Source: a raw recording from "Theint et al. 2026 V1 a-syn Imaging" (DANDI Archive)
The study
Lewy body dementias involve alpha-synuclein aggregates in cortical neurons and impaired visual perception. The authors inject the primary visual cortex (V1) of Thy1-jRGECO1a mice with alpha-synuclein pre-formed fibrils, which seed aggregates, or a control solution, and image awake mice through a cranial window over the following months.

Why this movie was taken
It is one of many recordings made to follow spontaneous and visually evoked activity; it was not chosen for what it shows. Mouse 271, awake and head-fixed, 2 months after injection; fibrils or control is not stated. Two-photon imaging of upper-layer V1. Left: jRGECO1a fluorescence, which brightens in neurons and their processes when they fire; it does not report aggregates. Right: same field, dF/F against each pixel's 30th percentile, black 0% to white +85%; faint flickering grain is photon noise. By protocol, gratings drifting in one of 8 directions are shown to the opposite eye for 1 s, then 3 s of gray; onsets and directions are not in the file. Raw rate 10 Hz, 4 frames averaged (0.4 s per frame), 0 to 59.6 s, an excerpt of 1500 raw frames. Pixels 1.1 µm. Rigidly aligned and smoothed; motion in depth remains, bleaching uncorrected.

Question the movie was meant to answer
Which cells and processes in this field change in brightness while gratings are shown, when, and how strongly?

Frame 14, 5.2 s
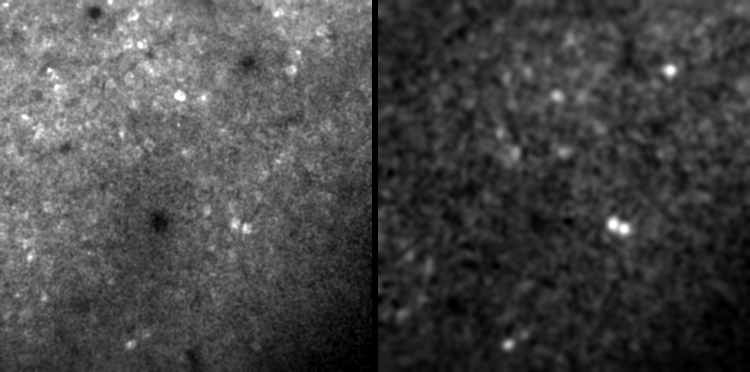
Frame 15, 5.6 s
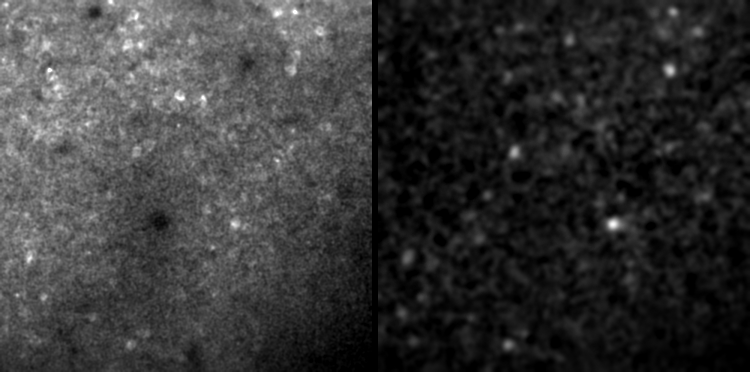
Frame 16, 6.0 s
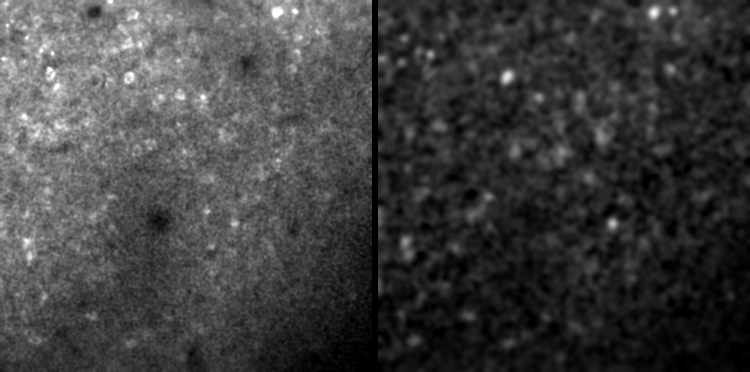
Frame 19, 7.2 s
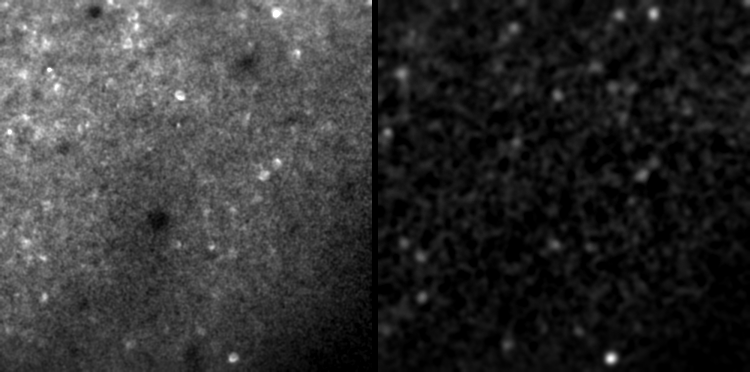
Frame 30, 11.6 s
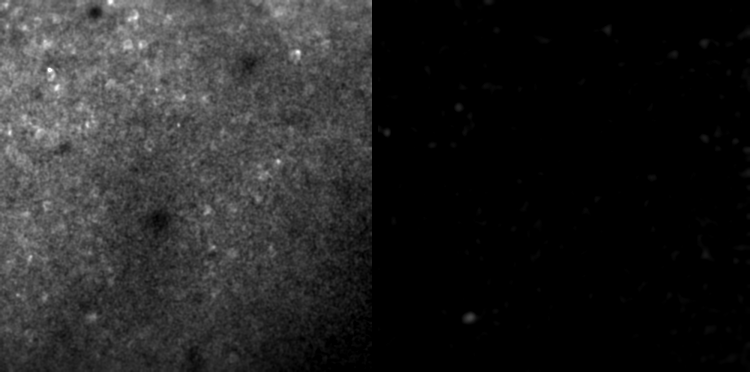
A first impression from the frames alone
Two nearby neurons appear to swap the lead between two presentations of what is probably the same grating. Seen: the left soma of the two is clearly active at 5.2 s and dominates the field at 17.2 s. At the matching times 32 s later (37.2-37.6 and 49.2 s) the right soma is the stronger one. Direction-selective and left-of-centre cells in the 37.2 s response keep their places, so this is not lateral misregistration. The right soma was already active at 10.0 and 13.6 s, so it is not new. In the frames shown, the left soma is often active up to about 27.6 s and contributes little afterwards, although its ring is still visible at 37.2 s. The notes call each of them 'an upper-centre soma', so the 32 s repeat hides this change of identity. Inference: fast change in responsiveness, adaptation, or competition between neighbours. A small focal shift favouring one cell is the main rival.

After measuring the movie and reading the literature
One neuron goes quiet; its neighbour stays unchanged
Two neighbouring visual-cortex neurons reverse which is brighter in two of seven presumed stimulus repeats, because one becomes quiet while activity across the field also falls, and the other stays as sporadically active as before.

Tests that came out against a change of identity come first. A circular shift that keeps L's slow structure gives p=0.17 for its decline, and across 79 active ROIs coupling to the population does not predict decline (rho -0.04), which weakens my own mechanism. Tests against stimulus direction, pupil and running cannot be run, since none is in the file.

The first reader proposed that two neighbouring V1 neurons exchange the lead between two presentations of the same grating, 32 s apart. Population responses correlate positively only at a lag of eight 4 s cycles (+0.21, p<0.001), as a repeating order of eight directions would give. Directions are inferred.

Seen: two distinct somata about 25 µm apart. The lead reverses in 2 of 7 matched cycle pairs. At 17.2 vs 49.2 s it is clear (L/R 0.55/0.09, then 0.02/0.56). At 5.2 vs 37.2 s both cells fire first, then mainly R, and R's response is similar in both rounds. Over whole rounds only L changes: 20 event frames to 3, against 10 and 10 for R. So this is one cell going quiet, not an exchange. Reversals of this kind are common, in 14 of 66 near pairs and 590 of 3081 pairs at any distance.

A focal change is unlikely: resting contrast holds (1.335 to 1.317; 1.306 to 1.313), whereas simulated 2 px blur gives 1.25. Template match is slightly lower in R's events (0.781 vs 0.794 at rest), so small depth motion is not excluded. Competition fails: correlation is -0.03. Bleaching takes part of L's decline but not all.

The field also quietens: 54 of 79 active ROIs lose event frames, 13 gain. L is the most population-coupled of the 79; R is 52nd, and R's onsets are timed to the stimulus cycle (r=0.86, p=0.001). A state change that silences a strongly coupled cell fits this pair, but is untested, and regressing out the population leaves 0.059 of L's 0.135 decline (5th of 79). A cell-specific part remains possible.

The clip holds less than two rounds of a longer recording, so sparse bouts could look like lasting loss. Unreliable single-cell responses, state-dependent gain and mixed adaptation in mouse V1 are published (PMC4040453; PMC8873261; PMC8397750). The source paper could not be read. Nothing here bears on fibril pathology. Ordinary variability; low interest.

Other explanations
1. Cell-specific loss of responsiveness or adaptation in L, about 20%. For: the residual decline above. Against: L is not visibly stimulus-locked; matched-cycle r is -0.33; slow-structure test p=0.17. Stimulus-specific adaptation cannot be tested without directions.
2. Focal shift (first reader's main rival), about 5%. For: depth motion is uncorrected. Against: resting centre/surround contrast is stable, L 1.335±0.013 to 1.317±0.008, R 1.306±0.011 to 1.313±0.010; simulated 2 px blur lowers both to about 1.25. That simulates blur, not a true axial shift. Lateral shift is ≤0.2 px and early and late templates correlate 0.97. Against my reading: frame-to-template correlation is slightly lower in R events (0.781) than in L events (0.796) or rest (0.794), so small depth motion during R events is not excluded.
3. Competition between L and R, about 3%. Against: correlation -0.03, 44th percentile of circular shifts; they rise together at 1.2, 5.2 and 37.2 s; R does not gain overall.
4. Bleaching or saturation as sole cause, about 2%. Global fluorescence falls 4.5%; L's loss is smaller but remains with separate baselines. Clipping hides early L amplitude, so it works against the finding.
5. Fibril pathology: untestable; aggregates and group are not known.

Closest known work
Nearest: PMC4040453 (opened at passages): two-photon imaging of mouse V1, response Fano factor 1.39, random fluctuation partly dissociated from tuning. Same: unreliable single-cell responses to gratings. Differs: many trials with known directions. Nothing of general kind is left as new here; only this one pair's case.
PMC8873261 (opened at passages): in mouse V1 some pyramidal cells depress and others in the same field sensitise during 10 s gratings; locomotion raises gain. Differs: within one long stimulus, not across 32 s.
PMC8397750 (opened at passages): states that V1 stimulus-driven activity is highly variable across trials in a session. Differs: natural movies, weeks.
PMC5289925 (abstract opening only): neurons have distinct degrees of modulation by locomotion. Differs: behaviour known, 14 days.
PMC9981605 (abstract opening only): adaptation and expectation change V1 grating responses. Differs: designed sequences.

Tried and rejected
Coupling as the general cause of decline: rho -0.04 over 79 ROIs, not supported. Focal and lateral shift: none found, with simulated blur as positive control. Competition: no anticorrelation. Bleaching: separate baselines reduce the effect but keep it. 32 s repeat: population lag-8-cycle correlation +0.21 here and +0.12 in mouse 899, all other lags 1-10 negative in both (permutation p<0.001); not detected in the other three grating movies or the black-screen movie, so the premise is supported in 2 of 5 grating movies. Following L and R to 3 months: alignment only 0.23 and no matching cells; flat traces there are not evidence. Excerpting: only raw frames 228-827 of 1500 are shown, about two rounds, so a cell with sparse bouts of activity would look as if it had changed for good. Four-frame averaging and smoothing blunt peaks but cannot make a 20-to-3 drop in event frames in one of two cells.

